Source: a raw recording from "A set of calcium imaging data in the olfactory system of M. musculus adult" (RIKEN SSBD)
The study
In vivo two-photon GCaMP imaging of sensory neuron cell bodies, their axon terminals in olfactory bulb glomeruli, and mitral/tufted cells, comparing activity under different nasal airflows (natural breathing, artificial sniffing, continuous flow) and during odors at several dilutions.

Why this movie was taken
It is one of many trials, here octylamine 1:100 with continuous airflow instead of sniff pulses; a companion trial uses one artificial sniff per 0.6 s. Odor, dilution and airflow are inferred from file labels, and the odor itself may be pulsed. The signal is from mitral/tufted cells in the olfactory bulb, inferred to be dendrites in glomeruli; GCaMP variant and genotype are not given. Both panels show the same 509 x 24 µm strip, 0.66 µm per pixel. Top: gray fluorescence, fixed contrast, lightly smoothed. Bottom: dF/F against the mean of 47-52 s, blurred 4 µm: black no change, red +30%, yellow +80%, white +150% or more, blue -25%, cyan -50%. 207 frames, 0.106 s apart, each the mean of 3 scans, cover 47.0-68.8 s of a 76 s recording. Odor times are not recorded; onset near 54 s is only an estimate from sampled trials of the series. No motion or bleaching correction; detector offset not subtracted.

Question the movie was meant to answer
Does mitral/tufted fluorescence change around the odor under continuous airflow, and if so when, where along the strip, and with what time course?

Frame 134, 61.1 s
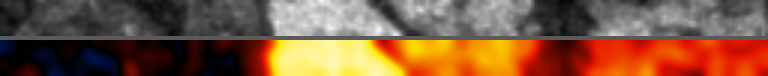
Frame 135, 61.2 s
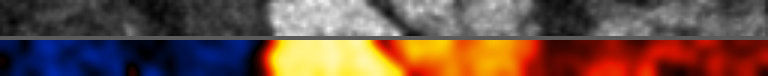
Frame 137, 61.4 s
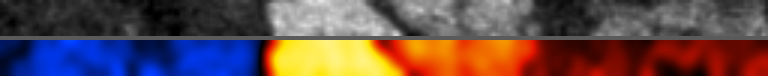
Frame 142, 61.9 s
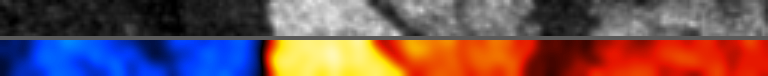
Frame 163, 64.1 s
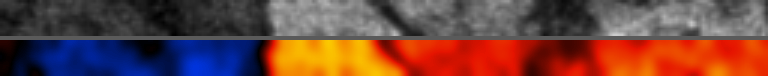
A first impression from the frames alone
Output neurons fall from strong bursting to deep, seconds-long suppression while the adjoining group stays above +100%. Seen: the first two glomeruli go from about +75% at 60.7 s through baseline at 61.1 s to about -25% at 61.9 s. They need about 4-5 s to recover, while the building group holds above +100% at first. Their neuropil becomes almost as dark as the gaps. Known: GCaMP can fall below rest only if resting calcium falls. Inference: these output neurons have considerable tonic activity at rest that is switched off after the odor, by interneuron inhibition, depressed sensory release or intrinsic after-hyperpolarization. The opposite states side by side argue against focus or laser change as the main cause.

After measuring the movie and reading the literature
Two olfactory glomeruli dim after strong odor ends
In four of four trials from one strip of mouse olfactory bulb, two neighboring clusters of output-neuron fibers that pulsed with a strong odor fell below their resting signal for a few seconds when it ended, while the cluster beside them stayed bright.

What cannot be tested comes first. No spikes, sensory-axon signal, glutamate signal, drug or reference channel comes with these files, so the cause of the fall is untested.

What is seen is clear. Mitral and tufted cells are the output neurons of the olfactory bulb. In 2 of 5 measured glomerular regions, and in 4 of 4 octylamine trials, the signal drops below rest when the odor response ends. In the main movie L1 and L2 go from +71/+80% at 60.7 s to -28% at 61.9 s, about 11 pre-odor standard deviations, and are back within noise at 64.9 and 65.6 s. Averaged over three sniff cycles, the minima in the four trials run from -23% to -34%. The adjoining group stays above baseline, but above +100% only until 62.6 s, so that wording holds for about the first third.

Motion, focus or laser change is a poor explanation, given the sharp border, opposite signs and shift of at most 0.33 um. Averaging and blur cannot create a four-second dip this wide. The detector offset makes the displayed dip too small: with dark gaps as background, 66-85% of resting signal is lost in the two continuous trials. That depends on the background chosen, and one gap carries glomerular light. It supports the first reader's inference of considerable resting activity, without proving it.

I first took the loss of airflow following as a second line of evidence. In the two periodic trials, L2's 0.6 s modulation falls to 0.018-0.021, indistinguishable from noise (95th percentile 0.047), and L1's falls less. But relative to the signal that remains, it falls in only 1 of 4 glomerulus-trials. A floor or indicator effect explains it as well, so I withdraw it as a separate result. Also against a private effect of L1 and L2, the right-hand group dips mildly, to -6.5 and -9.4%, in both periodic trials.

L1 and L2 are the earliest responders in all four trials. Lost excitatory drive to them is my preferred account, at about 50%. Direct inhibition and after-hyperpolarization remain open; the right-hand group's similar odor response without undershoot in the continuous trials argues only weakly against the latter.

The nearest paper opened, PMC8059884, ties output suppression to reduced glutamate; PMC3578271 shows calcium falling as tonically active bulb neurons are silenced; PMC3027679 shows airflow sustaining mitral firing. What is left as new is the multi-second undershoot after excitation in two glomeruli of one strip, apparently one mouse. The probable source, Iwata et al. 2017, could not be read and may already plot it.

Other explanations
1. Direct interneuron inhibition of L1/L2 (about 25%). For: active neighbors. Against: none decisive; it predicts both the fall and the flattened modulation.
2. Intrinsic after-hyperpolarization or calcium clearance undershoot (about 20%). For: follows strong bursting; R, also strongly driven, dips mildly in the periodic trials. Against: in continuous trials R has a similar odor mean (+0.70 and +0.58, against L1/L2 +0.55/+0.61 and +0.56/+0.60) yet does not fall below baseline. This argument is weaker than I first wrote, because R does reach -0.065 and -0.094 (three-cycle mean) in 2 of 2 periodic trials.
3. Motion, focus, laser or detector change (under 5%). Against: sharp boundary, opposite sign next door, shift at most 0.33 um, 4 of 4 trials. No axial reference channel exists.
4. Airflow change at odor end. Not excluded: no stimulus traces. C and M still modulate at 0.6 s in 2 of 2 periodic trials, so airflow did not stop.
5. Processing: three-scan averaging and 4 um blur cannot make a 4 s dip tens of um wide. dF/F uses the 47-52 s reference only; the continuous baselines are flat and activity before 47 s is not shown, so an elevated reference cannot be wholly excluded. Offset makes the displayed depth too small, not too large.

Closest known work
Nearest, PMC8059884 (opened, passages): mitral/tufted calcium suppression nearly always accompanied by glutamate suppression. Differs: scored from odor onset to 0.5 s after offset. Left as new: a multi-second undershoot after odor in glomeruli that were excited during it.
PMC8474650 (opened, passages): off-dynamics in mitral/tufted glomeruli, including an off-activity increase followed by suppression (2/500). Differs: not an undershoot after bursting.
PMC3578271 (opened, passages): tonically active juxtaglomerular cells lose calcium when silenced by odor, confirmed by spikes. Differs: interneurons, during odor.
PMC3027679 (opened, passages): in rats nasal airflow alone drives mitral firing; no post-odor suppression in passages read.
PMC6597857 (opened, passages): inhalation-linked suppression in GCaMP depends on baseline activity; phasic.
PMC7378796 (opened, passages): sniff-locking of inputs and outputs.
PMC4585128 (opened, no matching passage; abstract): habituation by reduced sensory input.

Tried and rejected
Went against my reading: (a) modulation relative to remaining signal is not reduced in 3 of 4 glomerulus-trials; I withdraw the claim that these glomeruli stopped responding to airflow. (b) R falls below baseline in 2 of 2 periodic trials (-0.065, -0.094) and its modulation drops from 0.20-0.22 to 0.12, so suppression is not unique to L1/L2. (c) C in trial 27 returns to about baseline (-0.02), and M falls below +100% by 62.6-63.1 s. (d) M's modulation after odor exceeds its clean-air value (0.02-0.07), so 'keeps following' is unclear for M. (e) Structure correlation in L falls to 0.81 at the trough, which may be dimness or a small axial change.
Rejected methods: gray-panel dF/F (-0.67) because a black level is subtracted; recovery time constants (4.5-5.4 s) because the plateau is above baseline. The first motion script failed and was rerun. Relative modulation uses an assumed background and is unstable at the deepest trough (L1 in 28 gave 2.28).

